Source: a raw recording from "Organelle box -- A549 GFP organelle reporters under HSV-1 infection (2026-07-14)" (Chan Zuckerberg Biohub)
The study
Live A549 human lung adenocarcinoma cells, each well carrying one GFP-tagged organelle marker, were left uninfected or infected with mCherry-tagged herpes simplex virus 1 at MOI 3 and imaged every 3 h on a spinning-disk confocal.

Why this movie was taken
It is one uninfected control field among 17 control and 32 infected fields filmed with this marker; nobody chose it for what it shows. Four panels show one field. Top left: GFP-tagged ATP1B3, a plasma membrane marker, as a maximum projection that may not span the cells' whole depth. Top right: label-free phase, one plane. Bottom left: the virus's mCherry channel, one plane; no virus was added to this well. Bottom right: Hoechst (DNA), one plane. Six frames, at 0, 3, 6, 9, 12 and 15 h after virus was added to the infected wells; later frames, with no cells in focus, were cut. 0.351 µm per pixel. Contrast is fixed, gamma 0.7, and bright parts can saturate. Bleaching, drift and focus are uncorrected. Cells can move, divide or detach unseen between frames.

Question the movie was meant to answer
Without virus, what do the ATP1B3 signal, the cells and their nuclei look like over 15 h, and does anything change, for comparison with infected wells?

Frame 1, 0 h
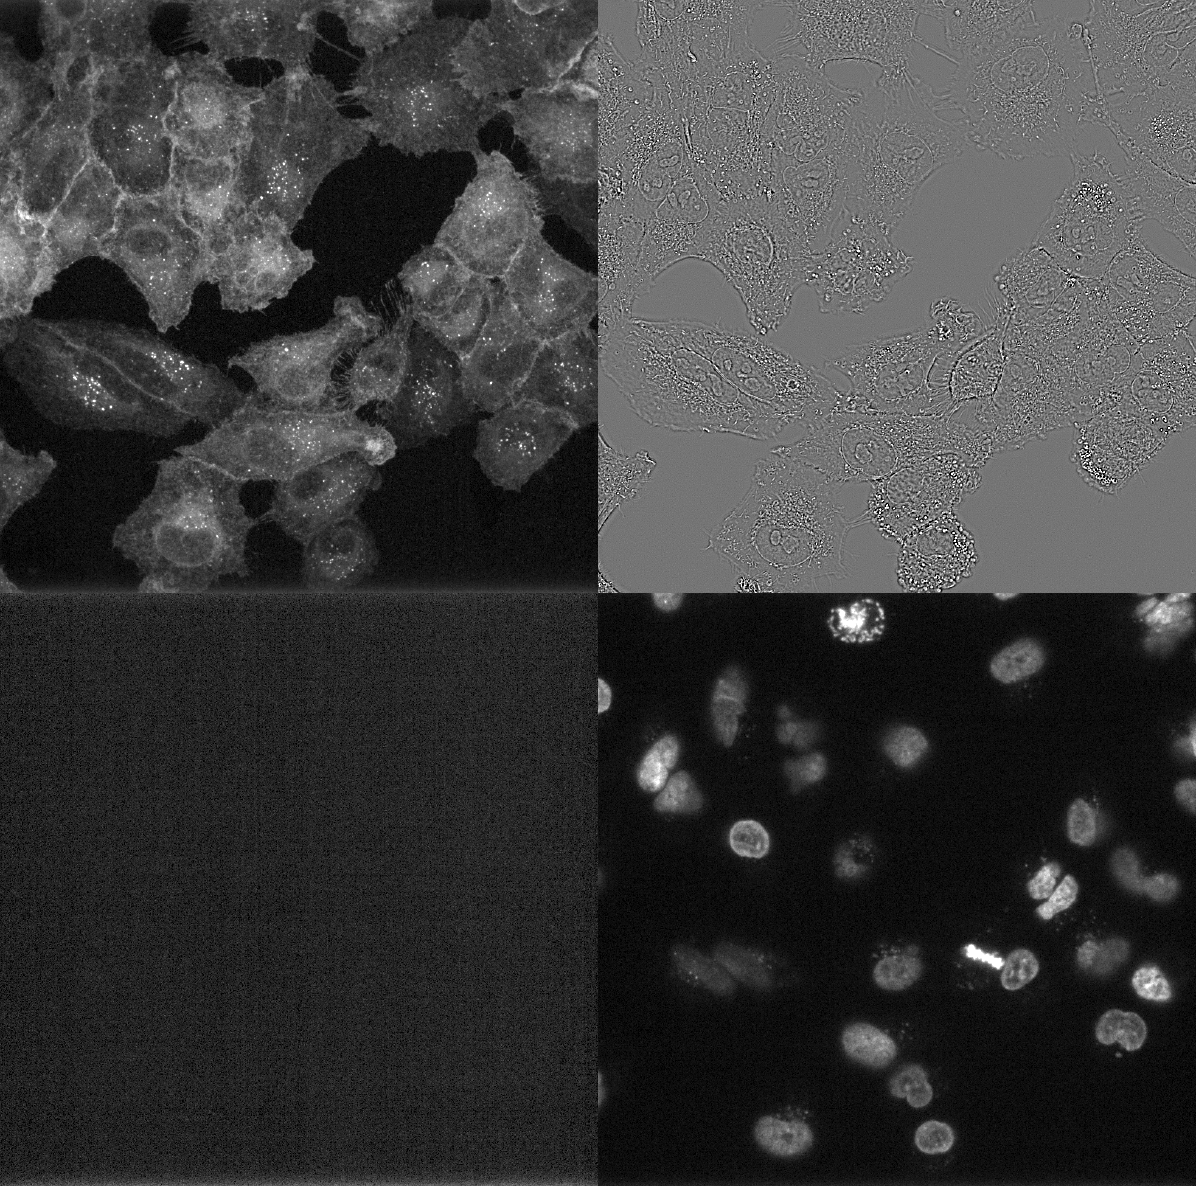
These A549 cells, a lung epithelial cancer line, carry GFP on ATP1B3, the β3 subunit of the Na⁺/K⁺-ATPase. In other work, β subunits help the catalytic α subunit fold, leave the ER and reach the plasma membrane [PMC8192048], where the pump exports three Na⁺ for every two K⁺ imported. Infection could disturb this surface traffic, cell shape or nuclear organisation; this virus-free well shows what growth, division and imaging do alone.

The cells are attached, spread and proliferating in a patchy layer that leaves about a quarter of the field bare. ATP1B3 covers their surfaces, outlines many cell–cell contacts and fills fine protrusions at free edges. A weak rim around some nuclei is probably pump subunit still in the ER and nuclear envelope, while the bright juxtanuclear puncta are probably endosomes or lysosomes; no second marker confirms this. Expression varies from cell to cell.

One small, contracted cell is in metaphase: its chromosomes form a compact Hoechst-bright plate, and ATP1B3-lined retraction fibres still tether it to where it had spread. Near the upper edge, condensed chromosomes sit inside a ring of Hoechst-bright puncta 15–20 µm across, in a cell that is still spread. This is probably early mitosis with dye-loaded vesicles held outside the forming spindle, although a dying nucleus is possible. Most other nuclei are smooth interphase ovals, some dim because they lie off the single focal plane, but a few are indented or bilobed, including one at the edge of the lower right group. The mCherry channel holds only background, as expected without virus.

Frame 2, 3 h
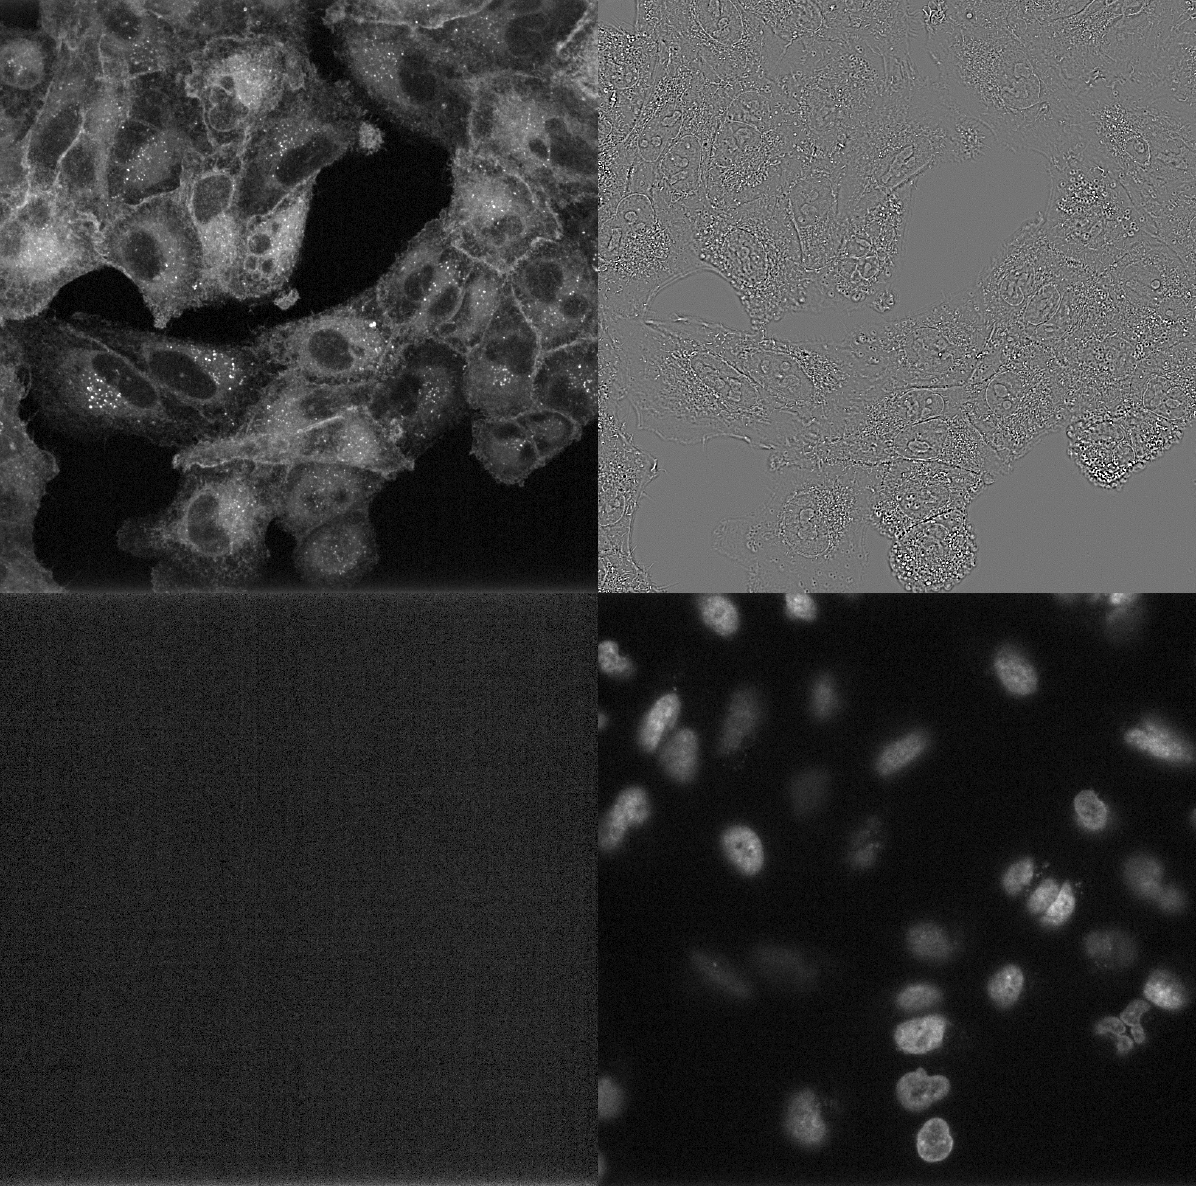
The uninfected layer keeps dividing and rearranging. The metaphase plate has gone, and smooth interphase nuclei now lie nearby among spread cells, so that cell has probably completed division and its daughters re-spread; neighbours shuffled too much to identify the pair. The condensed chromosomes ringed by puncta near the upper edge have also disappeared without leaving a condensed remnant, which favours early mitosis over death, though detachment remains possible. Cells have crept into small gaps and the central group now joins its neighbours more continuously, while the large gap stays open.

At the lower right group's edge, the cell that held one bilobed nucleus has become two: an ATP1B3-lined boundary now splits its former outline, and each half holds a small nucleus in two lobes. It has therefore probably divided unseen, leaving daughters with misshapen nuclei. Faulty chromosome segregation could explain the lobes; strong condensation typical of apoptosis is absent.

A cell bordering the large gap already had membrane-ringed round compartments; it now holds clearer ATP1B3-poor vacuoles, the largest about 8 µm across, possibly macropinosomes.

ATP1B3 still marks contacts and puncta. Nuclei now stand out as dark ovals, more likely because the projection samples different depths than because pumps left the surface. The mCherry channel remains at background.

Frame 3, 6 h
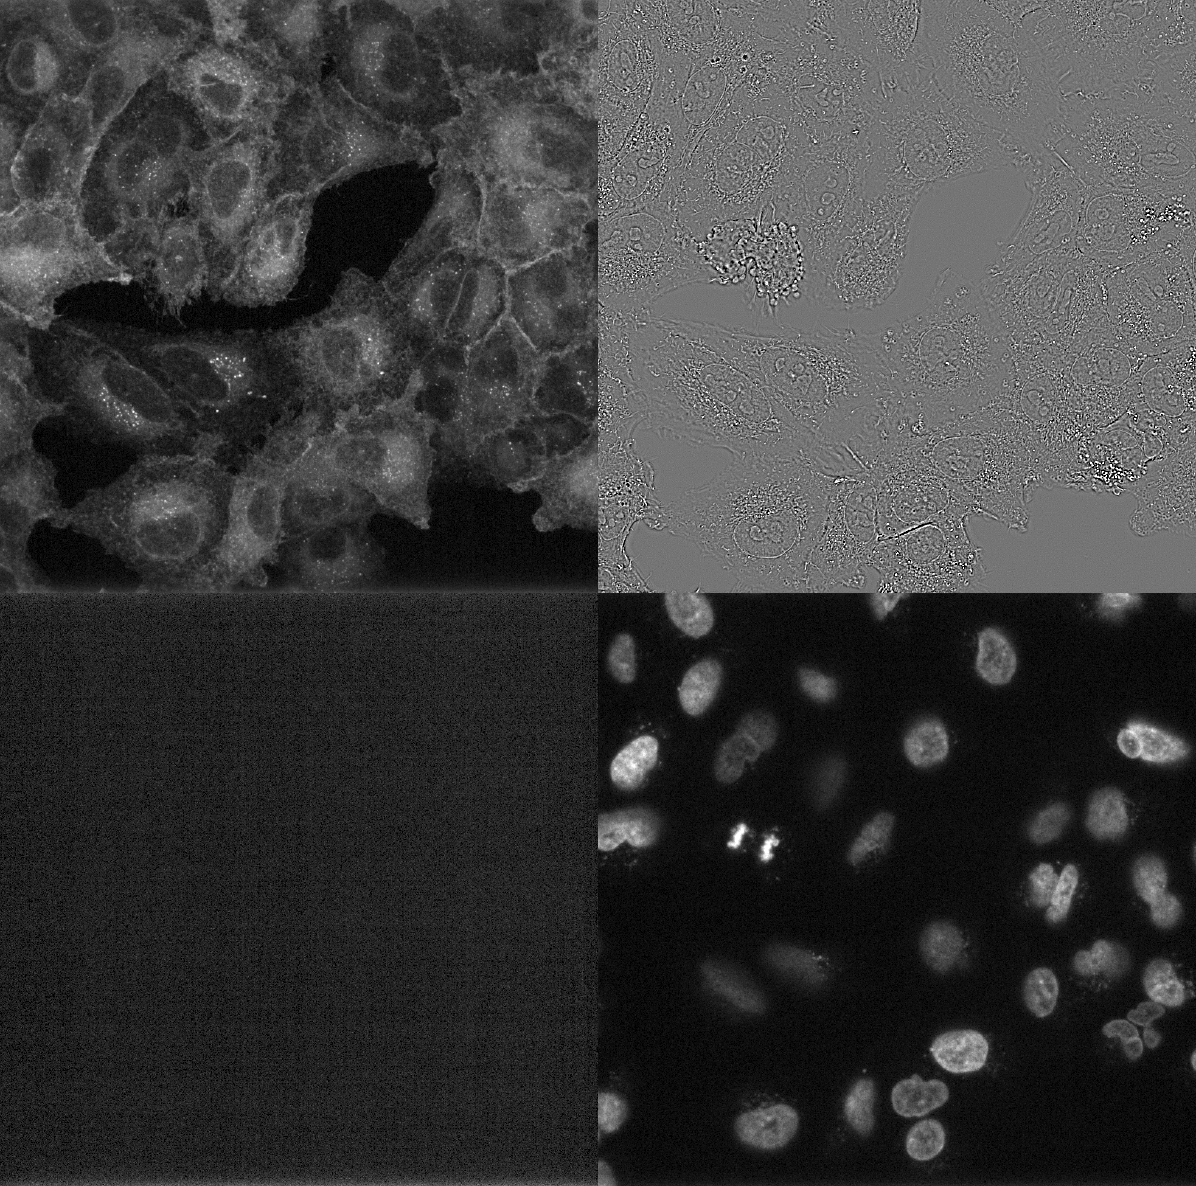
One uninfected cell is dividing, as growth continues. Beside the large gap, where an interphase nucleus lay at 3 h, two compact Hoechst-bright chromosome sets now stand about 11 µm apart, so sister chromatids have separated in anaphase. The cell has contracted into a rough, blebbed body with a cleft that may be the cytokinetic furrow, and ATP1B3-lined fibres still hold it to the substrate. This condensation belongs to division, not virus.

Neighbouring cells have spread across the upper part of the large gap and meet the opposite group, while others advance into the lower clearing, so bare area falls from about 22% to 15% of the field. ATP1B3 still lines contacts in the right-hand group, but across the layer its fine contact and edge contrast is about a quarter lower than at 3 h. Flatter cells, focus, projection depth or bleaching could cause that as easily as less pump at the surface. The vacuolated cell has lost its large vacuoles, fitting transient macropinosomes.

The two cells formed at the lower right edge remain side by side, each in its own ATP1B3 outline and each with an uncondensed, two-lobed nucleus, so their nuclear shape has outlasted the probable division. Faint Hoechst puncta around several nuclei are more evident, probably dye in lysosomes or mitochondrial DNA. mCherry remains at background.

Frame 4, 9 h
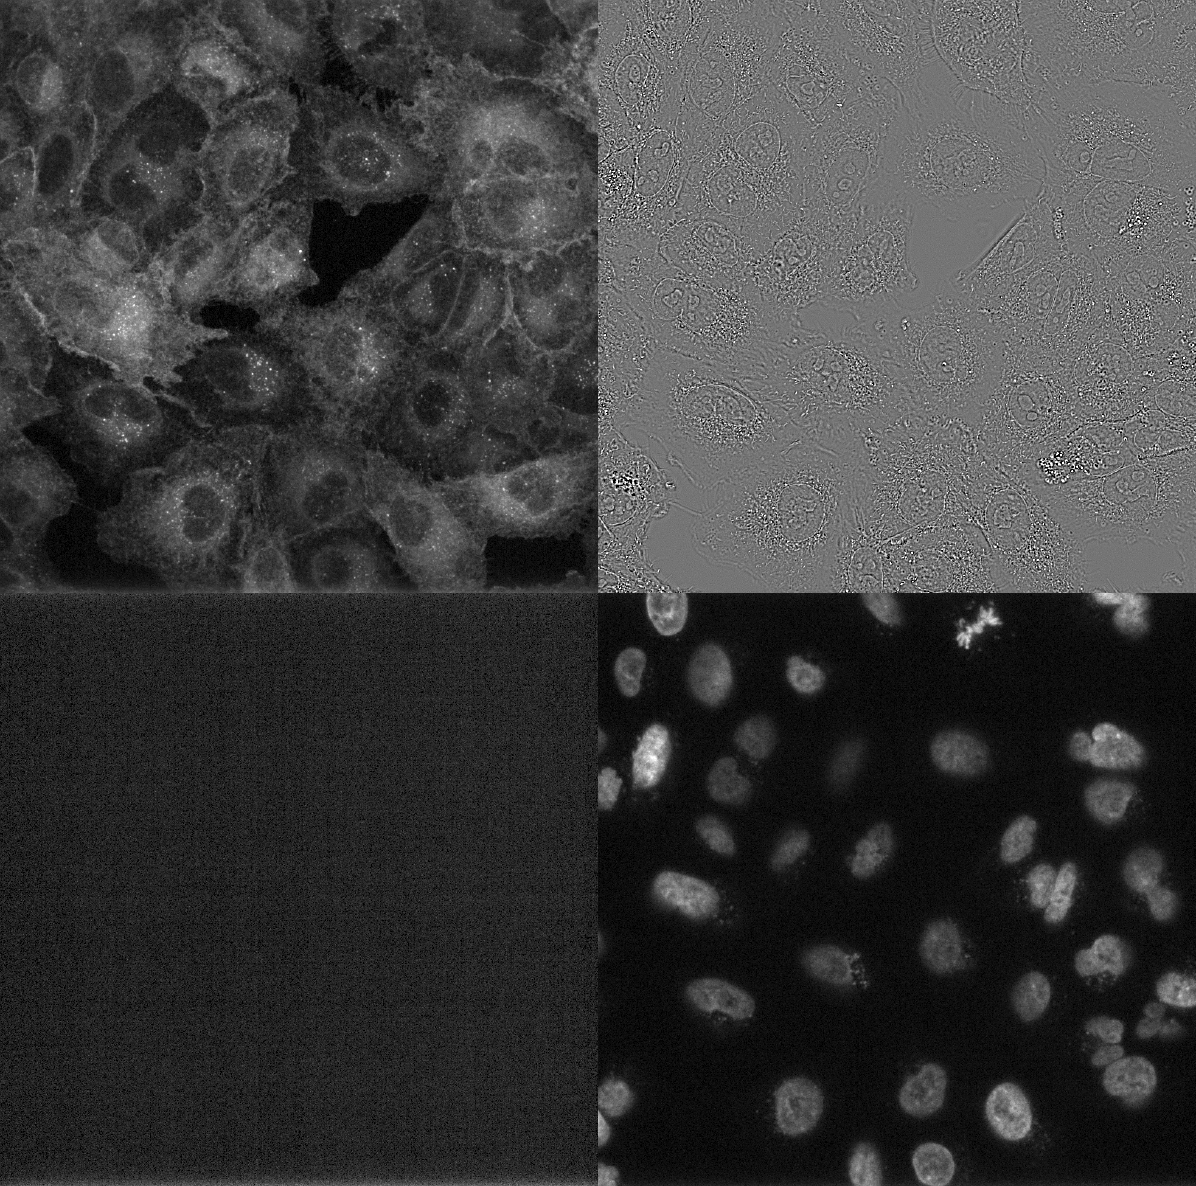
The uninfected layer is still dividing and closing its gaps. The anaphase cell has finished mitosis: two small, smooth interphase nuclei now lie about 26 µm apart where the chromosome sets were, in flattened, re-spread cells, so the earlier cleft probably was the cytokinetic furrow. Near the upper edge another cell has entered mitosis, its interphase nucleus replaced by condensed, scattered chromosomes. With no aligned plate, prometaphase is most likely, although delayed alignment is possible.

The strongly ATP1B3-positive cell on the left has migrated into the large gap behind a ragged leading edge. With the daughters' spreading, this leaves only two smaller openings there. Another cell now occupies much of the lower clearing, and bare area has halved since 6 h to about 7% of the field.

A previously bilobed or overlapping nuclear profile now appears as two separate nuclei, perhaps in one binucleate cell, with ATP1B3 puncta between them. The two lobed-nucleus cells at lower right are moving apart, their nuclei now about 18 µm from each other and still uncondensed, which supports their being separate daughters rather than one cell with a fragmenting nucleus. ATP1B3 remains on surfaces, contacts and puncta, and mCherry stays at background.

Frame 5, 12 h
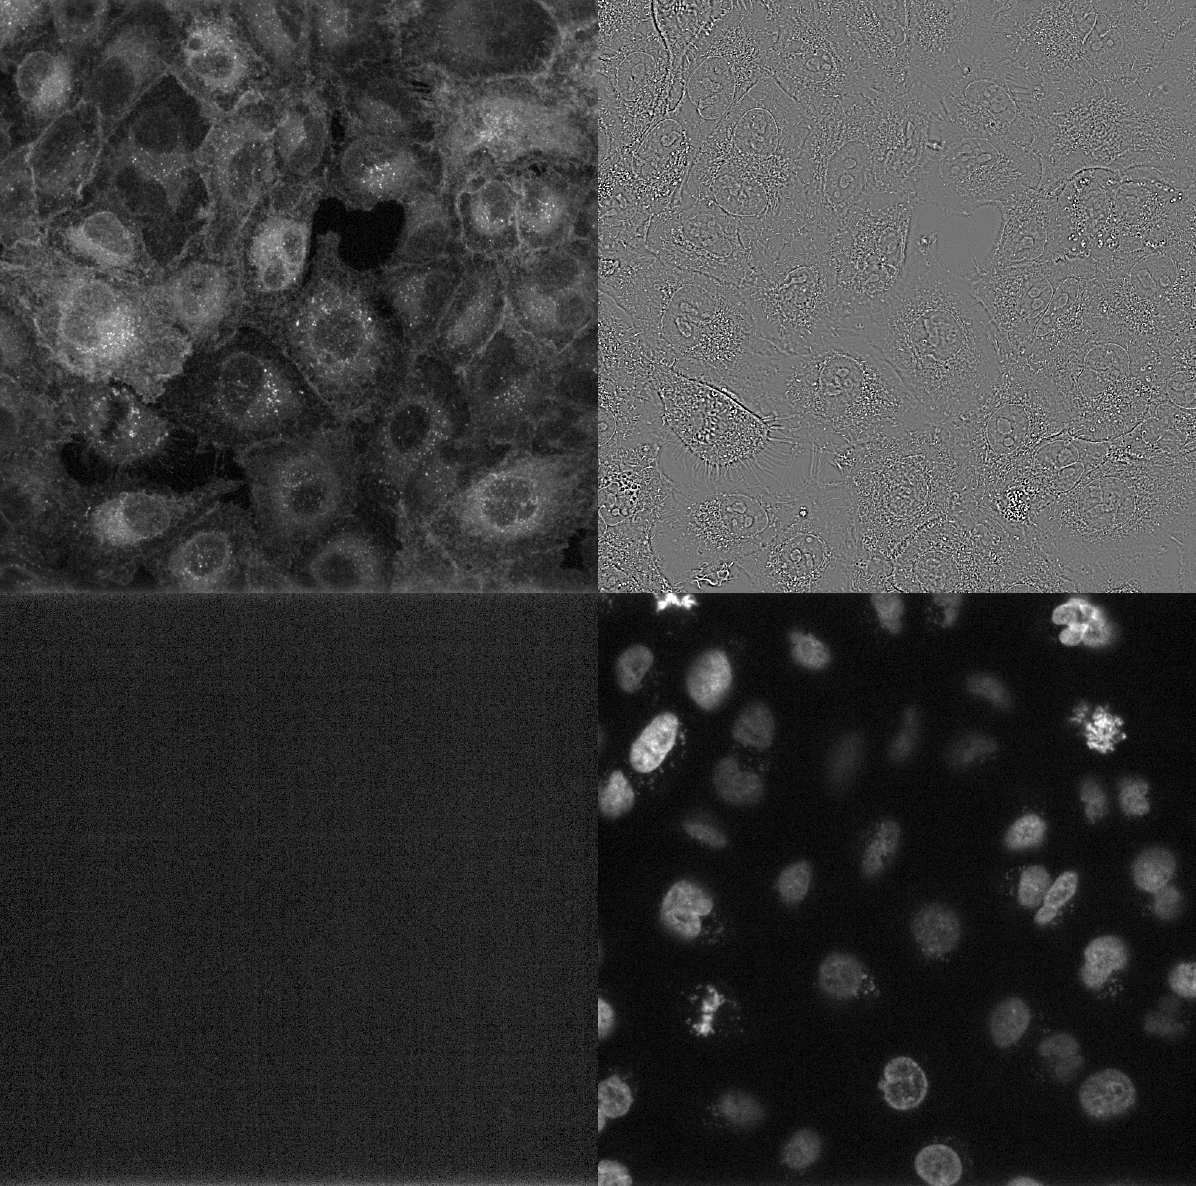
Division has picked up in the uninfected layer. On the right, one cell has gone from a single indented nucleus to two small, lobed nuclei about 15 µm apart, in compact cells with a strong ATP1B3 line between them, so they are probably daughters that have just completed or are finishing cytokinesis. Just above them, the multilobed nucleus has given way to a ball of condensed chromosomes with a side cluster, fitting prometaphase.

At lower left, another interphase cell has contracted and aligned most of its chromosomes in an irregular plate, with some still scattered, so it is probably congressing toward metaphase. Its withdrawal, and a neighbour shifting away, leave bare space beside it crossed by ATP1B3-lined retraction fibres. A fourth cell, cut by the upper edge, also has condensed DNA.

The 9 h prometaphase figure is gone and two new dim nuclei lie nearby, about 22 µm apart, so it probably divided. The smaller opening has closed and the large gap has narrowed. The two lobed-nucleus daughters at lower right have separated to about 38 µm, dimmer but still uncondensed, so misshapen nuclei have not stopped them surviving and moving. mCherry remains at background, so these striking chromatin changes arise without virus.

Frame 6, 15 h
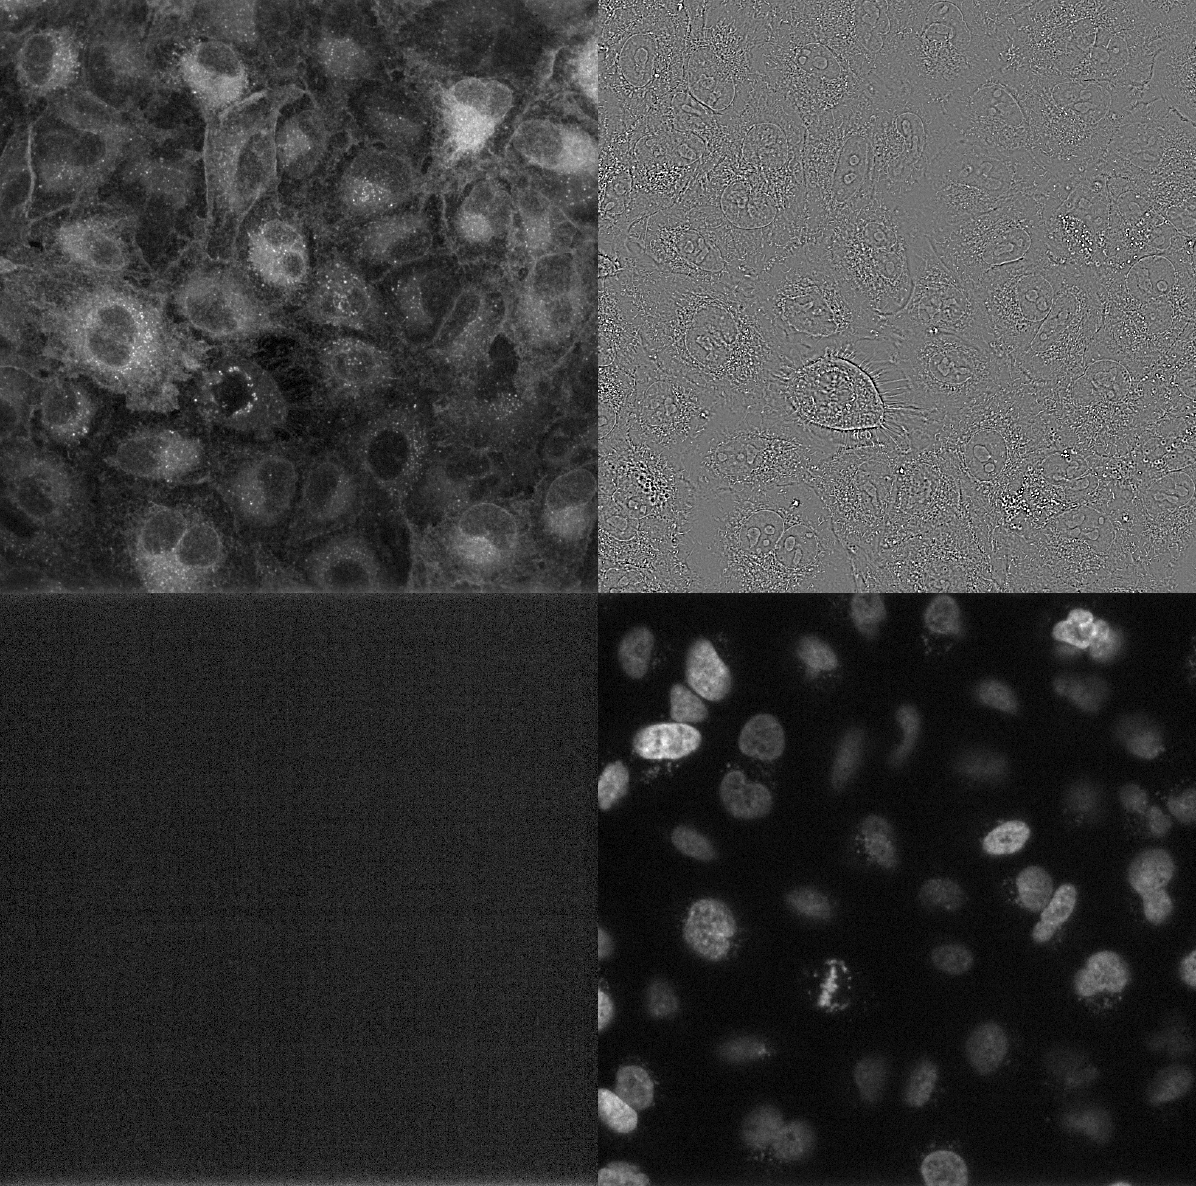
The uninfected layer is in a burst of division that is closing its gaps. The upper-right prometaphase has given way to two dim nuclei about 26 µm apart, each with strong juxtanuclear ATP1B3, so its formerly multilobed nucleus did not prevent division. The aligning cell at lower left has also probably divided, though its daughters are less certain. Two more interphase cells, one central and one lower down whose peripheral chromatin at 12 h may have marked early prophase, have each been replaced by a pair of smaller nuclei and probably divided unseen.

Left of centre, another cell has rounded onto retraction fibres with a metaphase plate. Hoechst puncta and ATP1B3 puncta ring its chromosomes at similar positions, favouring lysosomes or endosomes over mitochondrial DNA, probably kept outside the spindle.

Spreading cells have closed the large gap and mostly refilled the lower-left clearing. mCherry remains at background, so condensation, rounding and ATP1B3 redistribution can all occur without virus.

